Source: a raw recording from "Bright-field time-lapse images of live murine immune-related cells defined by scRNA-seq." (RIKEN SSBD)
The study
Single live mouse cells were filmed without labels, then isolated by an automated cell picker and profiled by single-cell RNA sequencing, which assigned each cell's type. One set covers three cell lines (T cell, leukemia, hematopoietic progenitor), apparently imaged as a mixture (inferred from the file name); another covers primary blood CD4+ T, CD8+ T and B cells.

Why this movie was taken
It is one of many recordings pairing a live cell's appearance with its sequenced type, and was not chosen for any event. This cell was assigned to the T cell line. Greyscale transmitted light, Nikon Ti2-E, 20x objective, one focal plane; brightness is optical contrast and depends on focus, not a reporter. 30 frames, 1 min apart, 0 to 29 min. The field is a 32 x 32 µm crop, enlarged 4x from 100 x 100 pixels (0.08 µm per pixel as shown), so fine detail is limited. The crop appears re-centred on the cell in each frame (inferred), so travel across the dish cannot be read. Contrast is fixed; no frames were dropped or averaged. No treatment is recorded; medium, temperature and substrate are unknown.

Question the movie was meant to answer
What do the outline, size and internal texture of this live cell look like over 29 min, and do they change?

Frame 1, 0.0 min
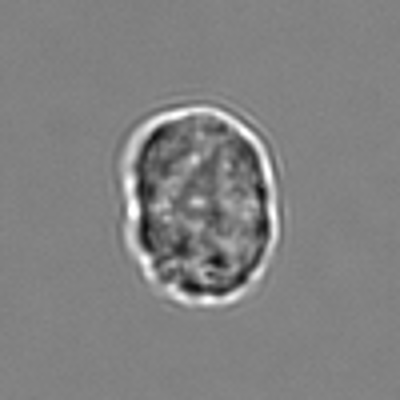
This is a single living mouse T-line cell, identified only afterwards by its RNA, with nothing labelled. In lymphoid cells a large nucleus usually fills most of the volume, leaving a thin layer of cytoplasm with mitochondria, vesicles and the centrosome. Beneath the membrane, an actin-myosin cortex holds tension against internal pressure. A relaxed cell in suspension rounds up, whereas uneven cortical tension, or actin pushing at one side, elongates it or raises blebs and ruffles. With no treatment recorded, the movie tests how much a cell's shape and interior vary on their own over half an hour.

The cell is now about 12 by 16 µm, a large size typical of a growing line rather than a small resting lymphocyte. Its continuous, sharp border and dense interior suggest an intact membrane, and I see no large blebs or shrinkage that would suggest death. It is not at rest as a sphere: it is oval, with shallow dents along one flank and an uneven contour near one pole, so the cortex is probably under uneven tension. Coarser structures gather at that pole, probably vesicles or other organelles; the nuclear boundary cannot be resolved. The slight waist could also hint at division, but one frame cannot decide that.

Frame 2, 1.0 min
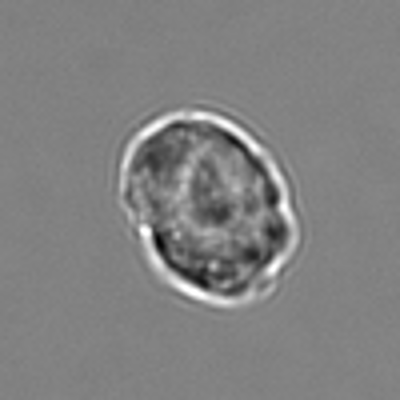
The cell's cortex is remodelling within a minute. The surface near the coarse-textured pole has bulged on one side, with a small, faint protrusion beside it, while a sharp notch now cuts into the opposite flank. Size is roughly unchanged, so the cell is probably redistributing its contents rather than swelling. Actomyosin probably pulls in at the dents while internal pressure or new actin pushes out where the cortex is weaker; at this resolution a small bleb and a ruffle look alike.

The cell has probably also turned in the focal plane: its long axis has tilted by about 25°, and part of the internal pattern has turned the same way by about 15° while keeping its arrangement. The coarser structures travel with it and still lie toward the same end, hinting at a persistent front-back organisation. A darker, elongated body 3–4 µm wide now shows near the centre; it may be a nucleolus or nuclear fold. Dents now face each other across the cell, but they mark off unequal parts and no paired nuclei are resolved, so changing shape is a better reading than division for now.

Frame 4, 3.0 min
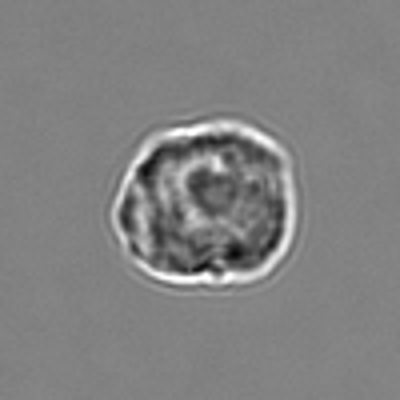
The cell's cortex keeps folding and relaxing, and the cell ends the interval rounder. By 2 min the small protrusion had gone and the earlier notch had smoothed, while a sharp cleft about 1 µm deep had cut into the opposite flank beside a rounded lobe; by 3 min it was no longer visible. Local actomyosin contraction that then relaxes could do this, though a roll could also hide the cleft. A shallow, one-sided, short-lived cleft weakens the case for division, since a cytokinetic furrow would normally persist and deepen.

The outline is now about 13 by 14.5 µm, angular, with a small pit on one side. Its projected area is slightly smaller, which shape change or tilting can explain without volume loss. Curved bands near one edge may be surface folds. The central body, about 4 µm across, was still present at 2 min and now stands out with a pale surround; its return in successive frames favours a lasting structure such as a nucleolus or nuclear lobe, though focus affects its contrast. Coarse structures no longer cluster at one pole, so the persistent front-back organisation I suggested is not supported.

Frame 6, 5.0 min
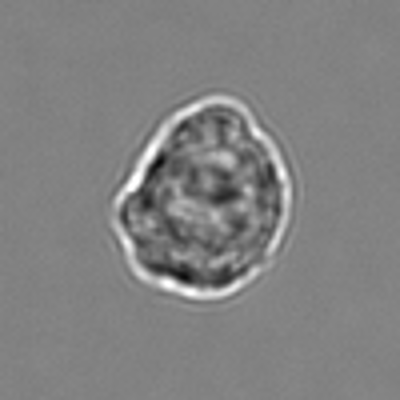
The cell pauses in a compact but still angular shape, then pushes out one end. At 4 min it was about 13.5 by 15.5 µm, no rounder than at 3 min, and the pit in its border had flattened out. Within the next minute one end pushed out into a broad, blunt lobe with a shallow shoulder on one side, while a small corner bulged from the opposite flank, leaving a pear shape about 14 by 16 µm. Cortical contraction toward the wider end, actin pushing at the lobe, or both could drive this. The lobe contains granular texture like the rest of the cell, unlike a fresh, clear bleb. The slightly larger outline could come from flattening or tilting, so it does not show growth.

The central body was still visible at 4 min, inside a curved line that may be part of the nuclear edge, which favours a nucleolus or nuclear fold. By 5 min it is less distinct, probably because deformation or rolling changed the focal section.

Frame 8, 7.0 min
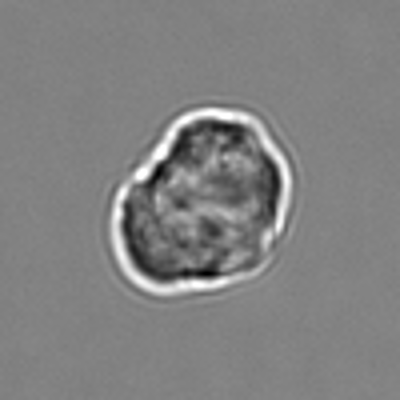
The cell pushes out a bleb-like protrusion and then partly takes it into its outline. By 6 min, a pale, finely textured pocket about 3 µm wide stands out on one flank, where the border was already faint at 5 min. Internal pressure has probably driven cytosol out there, past a weak or detached patch of cortex. A thin actin ruffle could also look this pale. By 7 min that flank is smoother and some texture reaches the faint edge, while a short, sharp piece of border remains just inside it. That piece may be the older cortex or a fold; in other cells a bleb rebuilds its cortex and retracts over about 1–2 min (PMC4632591).

Meanwhile, the corner on the opposite flank has broadened into a smooth, granule-filled lobe, set off from the blunt end by a shallow dent. Local contraction with contents flowing into the lobe would explain this, as would rolling. The cell is still about 15 µm across, with no clear furrow or paired nuclei.

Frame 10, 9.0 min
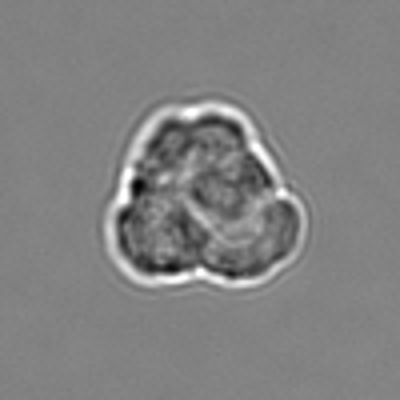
The cell finishes absorbing its pale bleb and then abruptly folds into three lobes. By 8 min it is angular, about 14 by 16 µm, and the loose piece of border has gone. That fits cortex rebuilding and bleb retraction, though rolling could also hide it. Within the next minute, sharp clefts up to about 1 µm deep cut in at several sites and a rounded lobe swells from the flank that had blebbed, so the cell spreads to about 15 by 16 µm with roughly a tenth more projected area. Cortical actomyosin probably tightens at the clefts and squeezes contents into softer regions between them. The new lobe is as grey as the cell body, unlike the pale pocket at 6 min, but more finely textured than the rest; it may hold cytoplasm with few large organelles.

The central rounded body is distinct at both times. At 8 min pale arcs border it although no cleft lies beside it. At 9 min a sharper pale curved line wraps one side and reaches toward the cleft beside the new lobe. It could be the nuclear edge, which would favour a nucleolus inside, or a surface crease continuing from the cleft. Several clefts marking off unequal lobes still argue against a single division furrow.

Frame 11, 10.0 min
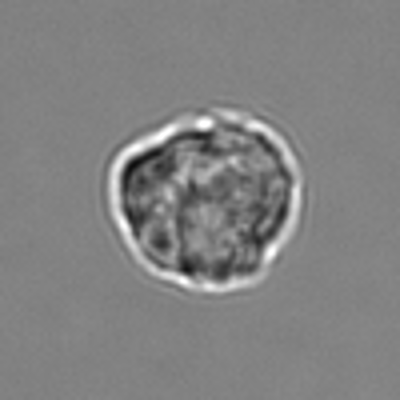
The cell lets its three-lobed fold go within a minute and returns to a rounded, slightly angular shape about 14.5 by 15.5 µm. The clefts were therefore reversible: actomyosin tension that had been concentrated at them has probably relaxed or spread around the cortex, letting internal pressure push the surface back out. Rolling could have helped hide them. Loss of all the sharp clefts at once further weakens division as an explanation.

The cortex is still uneven. A shallow notch remains on one flank, and elsewhere a faint border segment about 3 µm wide steps slightly outward beside a sharp kink, perhaps a new small bleb or ruffle.

The pale curved line is gone, but a nearly straight dark line about 7 µm long, edged by paler material, now crosses the interior and ends at a stretch of border without an obvious cleft. It could be a crease on the upper or lower surface, or a nuclear fold or edge, so losing the curved line does not settle what that was. The central body is indistinct again, and a dark spot in a pale surround now lies near one edge. It may be a vesicle, nucleolus or fold; I cannot match it to the earlier body.

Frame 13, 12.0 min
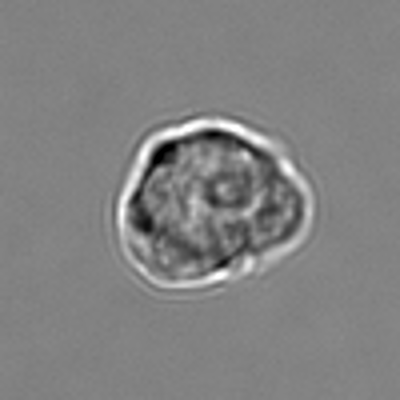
The cell refolds its cortex and pushes one end out again, so the rounding at 10 min was another brief pause. By 11 min the cell is about 14 by 15 µm, with a sharp notch where two stretches of border appear to overlap. Beside the notch, a pale, smooth crescent about 7 µm long lies under a faint border, probably a shallow bleb or ruffle. A minute later a cleft sets a smaller, granule-filled lobe, roughly 4–5 µm wide, apart from the main body, and the cell is about 13.5 by 16 µm; a thin pale pocket remains on the side where the crescent lay. Actomyosin probably tightens along the cleft while contents move into the softer end, though rolling may have shifted the notch; I cannot be sure it is the same one.

At both times a pale line runs inward from near the indentation, as at 9 min. That fits a surface crease, but pale arcs also bordered the central body at 3, 4 and 8 min with no cleft beside it, so the link is weak.

A rounded dark body about 3.5 µm across lies at the same site at 11 and 12 min, gaining a lighter centre at 12 min. It could be a nucleolus, vesicle or nuclear fold, since focus can alter this pattern. No paired nuclei are resolved.

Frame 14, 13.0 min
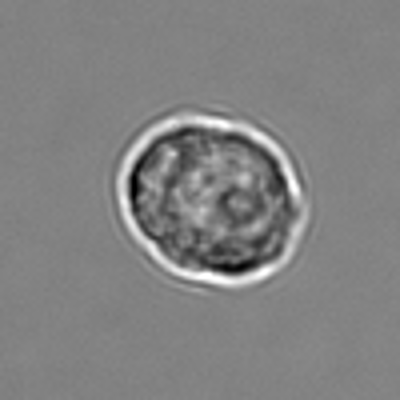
The cell relaxes its cleft and draws the granule-filled lobe back into one rounded body within a minute, as it did after the three-lobed fold. The outline is now a smooth oval about 13.5 by 15.5 µm, similar in area to before, so contents were probably redistributed as cortical tension evened out. The pale pocket by the far corner has also gone. A small notch with a faint border segment remains near one end. It may be what is left of the cleft or a new local contraction.

The cell has also turned: much of its internal pattern, including the ring-shaped body, is carried round by roughly 40° in the focal plane. The ring keeps its size of roughly 3.5 µm and moves less than 2 µm, so it is probably a real internal structure, such as a nucleolus or nuclear fold, although a large vesicle remains possible. A pale arc still borders it although the cleft has opened, so the arc does not depend on the cleft; part of the nuclear edge, or a bright optical surround of the body itself, is plausible.

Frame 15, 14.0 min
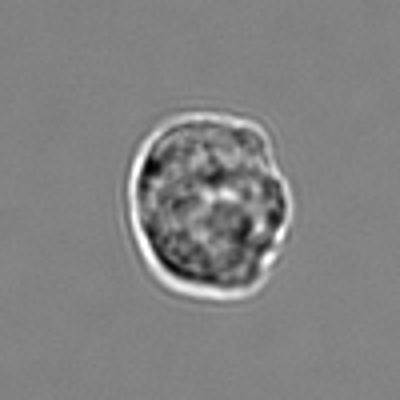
The cell breaks symmetry again within a minute, and this time folding is confined to one flank. Two indentations about 8 µm apart, one shallow and one sharp, now set off a bulging middle lobe, while the opposite side stays smoothly rounded. Actomyosin is probably contracting locally at the dents as internal pressure bulges the cortex between them. The lobe holds granular texture, so it is more than a fresh, clear bleb. Either dent could be the small notch seen at 13 min, deepened or carried round by rolling. With no matching furrow opposite, division remains unlikely.

The outline is about 13 by 15.5 µm and its long axis has swung by about 55°. Reshaping alone could do that in so slightly elongated a cell, and the internal pattern does not simply turn with it: at no in-plane angle does it match the one at 13 min. An out-of-plane roll, a shift in the focal section or moving organelles is therefore likelier than a flat turn. The ring-shaped body and its pale arc are no longer distinct. A greyer rounded patch lies nearby, but I cannot match it confidently, so the choice between nucleolus, nuclear fold and vesicle stays open. New strong dark and bright spots inside may be organelles or folds brought into the focal plane.

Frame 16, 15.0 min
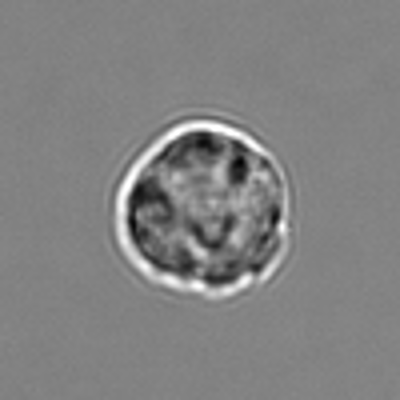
The cell relaxes the two-dented flank and its bulging middle lobe within a minute, and returns to a nearly round shape about 14 by 14.5 µm. Cortical tension has probably evened out again, as after the earlier folds, so contents spread back without clear evidence of swelling. The cortex is not smooth, however. Several small scallops, a few micrometres apart, now line one side, and a faint border segment about 4–5 µm wide lies between a small notch and a kink. The single large fold may have broken up into small ones, as patchy actomyosin contraction or slack membrane would allow, or rolling may have brought a wrinkled surface into profile.

The interior has changed as much as the outline and again matches no in-plane turn of the previous pattern, so the cell may have rolled over, or its organelles and focal section may have shifted. A dark U about 3.5 µm wide resembles part of the earlier ring in size, but I cannot match them. It and other strong dark patches partly surround a paler, finer-textured centre, possibly nucleus with organelles or folds around it; no nuclear edge is resolved.

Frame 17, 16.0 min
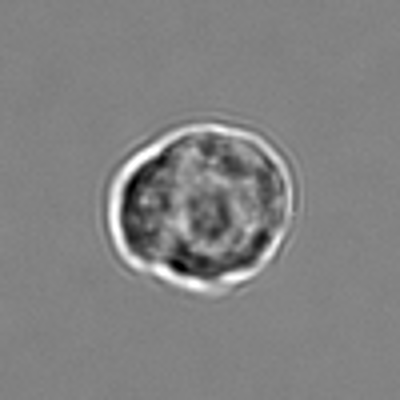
The cell smooths its fine scallops and gathers the deformation into one broad, shallow lobe, again within a minute. Two dents about 9–10 µm apart now set off this granule-filled end, giving an outline of about 13.5 by 15 µm. Actomyosin probably tightens modestly at the dents while contents shift into the softer end, though rolling could also bring existing folds into profile. The opposite flank has lost its notch and kink. One border segment still steps outward beside a second, overlapping piece, perhaps a fold or small bleb. The dents are shallow and mark off unequal parts, so they do not revive division.

The dark U at 15 min is replaced, about 2 µm nearer the cell's centre, by a rounded body about 3.5 by 4 µm with a mottled centre and pale surround. They may be the same structure in a different focal section, since some of the surrounding pattern is kept without turning. Its similarity in size to the earlier ring favours a lasting internal body, such as a nucleolus or nuclear fold, but no nuclear edge is resolved.

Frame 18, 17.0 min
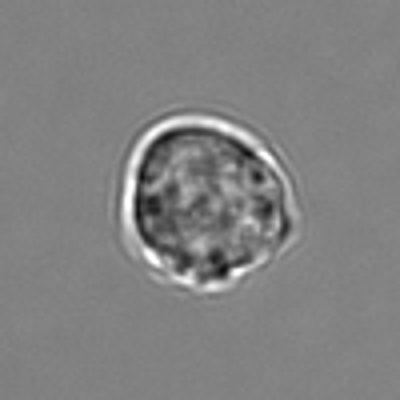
The cell takes its broad lobe back within a minute and confines its surface activity to one side. Both dents that bounded the lobe have opened, and more than half of the cortex is now a smooth, evenly curved dome, as expected where tension is balanced against internal pressure. The remaining border is small-scalloped and ends in a faint, pointed corner that reaches out about 1–1.5 µm. Actin may be pushing out a small ruffle there, or a bleb may be starting. The scallops suggest slack membrane gathered by patchy contraction. The cell stays about 14 µm across, so it redistributed its contents without clear swelling. Rolling could also have brought an already wrinkled surface into profile.

The central body is lost again, leaving fine mottling, so the cell probably turned or the focal section shifted. Several dark spots about 1 µm wide now lie around the periphery, perhaps vesicles or mitochondria in cytoplasm around a large nucleus. Those beside the scallops could instead be folds, and no nuclear edge is resolved.

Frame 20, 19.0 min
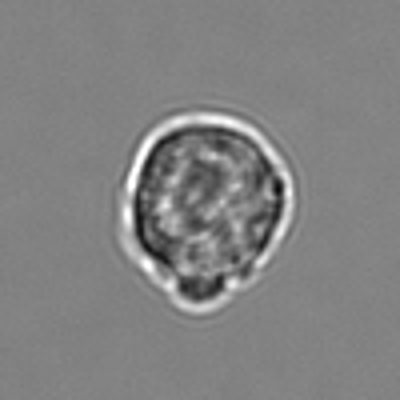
The cell briefly smooths its whole cortex, then pushes a small, tightly necked knob out of one end within a minute. By 18 min the scallops and pointed corner are gone, leaving a compact oval about 12.5 by 14 µm, as if tension had evened out. By 19 min a rounded protrusion about 4–5 µm wide and 2–2.5 µm tall stands between two sharp indentations, lengthening the cell to nearly 16 µm. Actomyosin probably tightens around its base while pressure drives cytoplasm through. Its dark interior differs from the pale bleb at 6 min and may hold organelles, though a small dome can also look dark optically. It is far too small a portion of the cell to suggest division.

At 18 min a dark, coarse crescent surrounds a paler, finely mottled centre, partly bounded by a bright arc. This is the best hint yet of a large nucleus within thin cytoplasm, and the knob forms at the end where the crescent lay. By 19 min the boundary is lost, probably through turning or a changed focal section.

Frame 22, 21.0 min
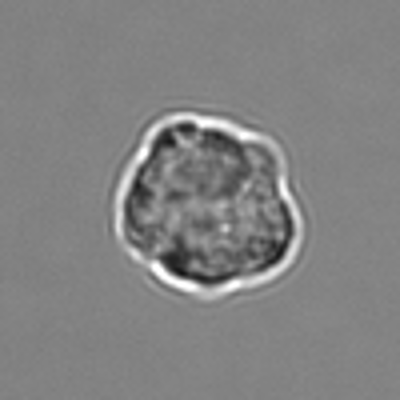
The cell reabsorbs its knob, then folds again at several places. By 20 min the knob has widened into a blunt, dark-filled end: the indentation on one side has opened into a straight flank while the other remains, so its neck probably relaxed unevenly. A minute later that end has shortened, and shallow dents scallop most of the border of a cell about 15 µm across. Cortical tension has probably become patchy again, though rolling may also contribute. The surviving notch may be the same one through all three minutes, a longer-lived fold than most.

One new lobe, about 5 µm wide, is about as grey as the main body and finely granular, so it resembles cell contents more than a clear bleb. A dark curved edge separates it from the body: it could be older cortex left behind by a bleb, a surface fold, or part of the nuclear edge. A compact dark spot 1.5–2 µm wide, perhaps a nucleolus or vesicle, stands out only at 20 min. Several unequal dents still do not suggest division.

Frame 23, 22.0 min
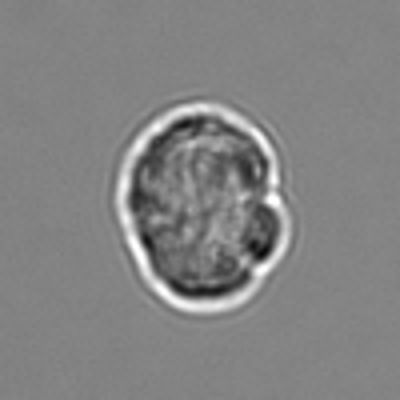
The cell gathers its scattered dents into one place, smoothing most of its cortex while a small lobe stands out from one flank. Two sharp indentations about 6 µm apart now bound this lobe, which projects roughly 1.5–2 µm. Actomyosin probably tightens around its base while tension evens out elsewhere. The lobe is dark with coarse spots, like the knob at 19 min and unlike the pale bleb at 6 min, so it may carry organelles. It now sits on the side of the cell rather than an end; a new protrusion or rolling could explain that. The cell has lengthened to about 13.5 by 17 µm with little change in projected area, which fits reshaping rather than swelling.

The dark-edged lobe at 21 min is gone. A bleb or surface fold could vanish this fast, but the internal pattern has also changed completely, so a nuclear edge could have left the focal section and the loss does not decide between them. Dark patches instead ring a broad, paler, finely streaked centre with faint arcs near both ends, again hinting at a large nucleus within thin cytoplasm, though no complete boundary is resolved. The small one-sided lobe does not suggest division.

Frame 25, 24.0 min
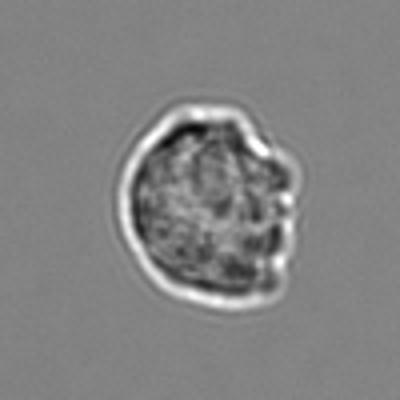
The cell loosens its necked lobe, then crumples the same flank into several smaller folds, so this side has stayed active for about three minutes. By 23 min the lobe is shallower: one bounding notch remains, the other indentation has opened, and a broad dent appears in the opposite flank. By 24 min that opposite dent is gone and the far side is a smooth dome, while three notches 4–5 µm apart scallop the active flank. Patchy actomyosin contraction probably gathers slack membrane there as tension evens out elsewhere, much as at 17 min. Faint border on one small lobe could mean a bleb or ruffle. The cell is still about 15 by 16.5 µm, without clear swelling.

Dark patches now crowd behind the scallops, perhaps organelles or the folds themselves. A tongue-shaped body, about 3 by 6 µm, is visible at both 23 and 24 min and could be a nuclear fold or lobe. The dark ring that hinted at a large nucleus has broken up, so that boundary remains unresolved.

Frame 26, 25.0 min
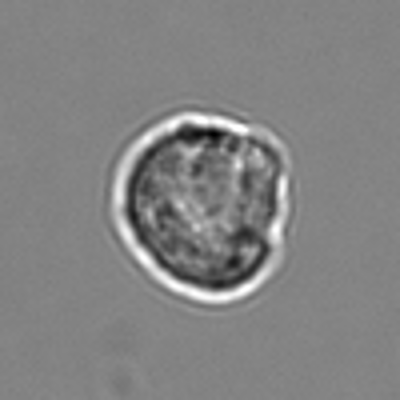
The cell relaxes most of its crumpled flank within a minute, replacing three closely spaced notches with one gently flattened face. Patchy actomyosin contraction has probably eased, letting internal pressure push the slack membrane outward. The smooth far side stays domed, and the outline is rounder at about 14 by 15.5 µm; that small reduction could come from reshaping or tilting. Recovery is incomplete: a sharp indentation persists at one end of the flank and a stepped border at the other, about 8–9 µm apart. These may be older notches that shifted, and the faint border beside each could be a fold or a small bleb.

The dark patches behind the scallops have mostly cleared with them, so many were probably the folds themselves rather than clustered organelles. A dark arc around a pale pocket remains beside the indentation. The tongue-shaped body is less distinct, though a pale line still marks one side, which fits a nuclear fold but does not establish one.

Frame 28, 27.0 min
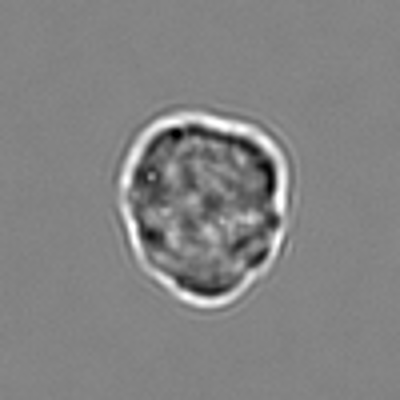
The cell pushes its flattened flank outward and then takes the bulge back, shifting the deformation to one end. By 26 min the face between the persistent indentation and the stepped border, now a dent, bulges into a broad lobe about 8 µm wide. Internal pressure probably pushed out this softer stretch while actomyosin held its edges. Granules and spots inside suggest more than a fresh, clear bleb. By 27 min the lobe has merged into one smooth, broad end of the cell, leaving a dark spot and slight kink near the old notch. Shallow dents on both sides now taper the opposite end, giving an outline of about 13.5 by 16 µm. Rolling may contribute, and these unequal, shallow dents do not suggest division.

A diffuse dark patch 1.5–2 µm wide lies near the centre at 26 and 27 min, perhaps a nucleolus, though the pattern around it is not kept. The ringed dots near the border at these times could be vesicles or lipid droplets, but they lie on opposite sides and cannot be matched. The tongue-shaped body is lost, leaving its identity open.

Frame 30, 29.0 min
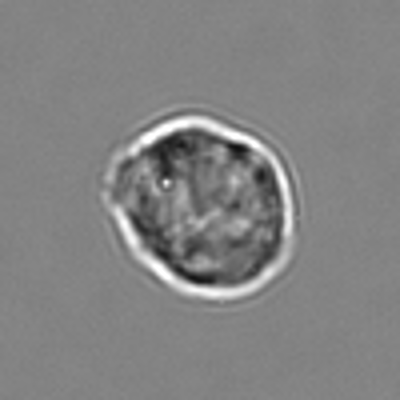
The cell shifts its surface activity from one flank to the opposite one, ending the movie still reshaping. By 28 min the tapered end has become a small corner, and a faint-edged bulge about 5 µm wide has emerged beside it, with a curved line just inside. That could be a bleb with older cortex beneath, or a fold. By 29 min this side is smooth, while a blunt, granular corner about 4 µm wide pushes out opposite. Cortical tension probably relaxed in one place and weakened in another, though rolling may contribute.

A ringed dot stays in the same region from 27 to 29 min, shifting 1.5–2 µm each minute, its centre going light, dark, then light. It is probably one small refractile vesicle or lipid droplet moving through focus, by rolling or internal transport.

Across 29 min the cell stays roughly 12.5–17 µm across, and its outline usually keeps little likeness to itself after two minutes. Indentations stay about 1 µm deep and reverse. I see no lasting furrow, progressive shrinkage or stable polarity, so this looks like a live, non-dividing cell with a restless cortex; with the nuclear boundary never resolved, its cell-cycle stage stays unknown.

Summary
This single T-line cell keeps reshaping its surface without dividing, progressively shrinking or settling into a lasting front and back. Its outline probably reflects a balance between actomyosin tension in the cortex and internal pressure, with actin perhaps pushing in places; none of these was labelled. It starts as a dented oval (0 min), becomes compact and angular (3–4 min), then extends a blunt lobe (5 min). A pale, bleb-like pocket appears at 6 min and is absorbed by 8 min. Sharp clefts fold the cell into three lobes at 9 min and are gone by 10 min. A lobe behind a cleft (12 min), a two-dented flank (14 min) and a necked knob (19 min) follow. The outline usually loses most of its likeness to itself within two minutes, with rounder pauses at 15 and 18 min. From 22 to 25 min one flank stays active longer; activity then shifts, and at 29 min a small corner protrudes. The cell also turns: its internal pattern rotated by about 15° at 0–1 min and 40° at 12–13 min.

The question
The movie answers this partly. Outline clearly changes: oval at 0 min, three-lobed at 9, nearly round with small scallops at 15, broadly dented at 21, and smooth with one corner at 29. Size shows no sustained trend: projected area varies between about 130 µm² (18 min) and 167 µm² (24 min) around a mean of 150, and one focal plane cannot give volume. Texture stays mottled and granular, but over most one-minute steps its pattern is replaced. In-plane turning explains a few steps; out-of-plane rolling, organelle movement and focus cannot be separated in the rest. No complete nuclear boundary is resolved. The border stays continuous, without a persistent furrow, which fits a live, non-dividing cell. Two other cells of this line differ: one reshapes as restlessly, while the other stays a smooth circle (147–152 µm²) and keeps most of its texture. A restless cortex is therefore a state a T-line cell can be in, not a fixed mark of the type.

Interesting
1. Protrusions vary in content: a pale pocket (6 min) and a pale crescent (11 min), a grey, finely textured lobe (9 min), a granular lobe (12 min) and a dark knob (19 min). Pale ones could be blebs, the others contraction-driven bulging of the cell body, but the range looks continuous. Confidence is moderate for the appearance, low for mechanism. Film membrane and F-actin every few seconds, then inhibit myosin II or Arp2/3; lowering Arp3 makes primary T cells bleb (PMC7028084).

2. A dark rounded body of about 3–4 µm with a pale surround recurs (1–4, 8–9, 11–13 and 16 min) and turns with the cell at 12–13 min. The quiet cell of the same line keeps a similar body at one site for 29 min. A nucleolus is the likeliest identity, since nucleoli can be seen without stain in other T-cell lines (PMC11169520), but a nuclear fold or vesicle is not excluded. Pale lines near it accompany clefts at 9, 11 and 12 min, yet arcs are there at 3, 4, 8 and 13 min without one, so whether clefts dent the nucleus is open. Image membrane, DNA and a nucleolar marker in three dimensions.

3. A ringed dot remains in one region from 27 to 29 min, its centre going light, dark, then light. It is probably a vesicle or lipid droplet crossing focus; identity is uncertain. Use lipid-droplet and lysosome dyes with fast z-stacks.

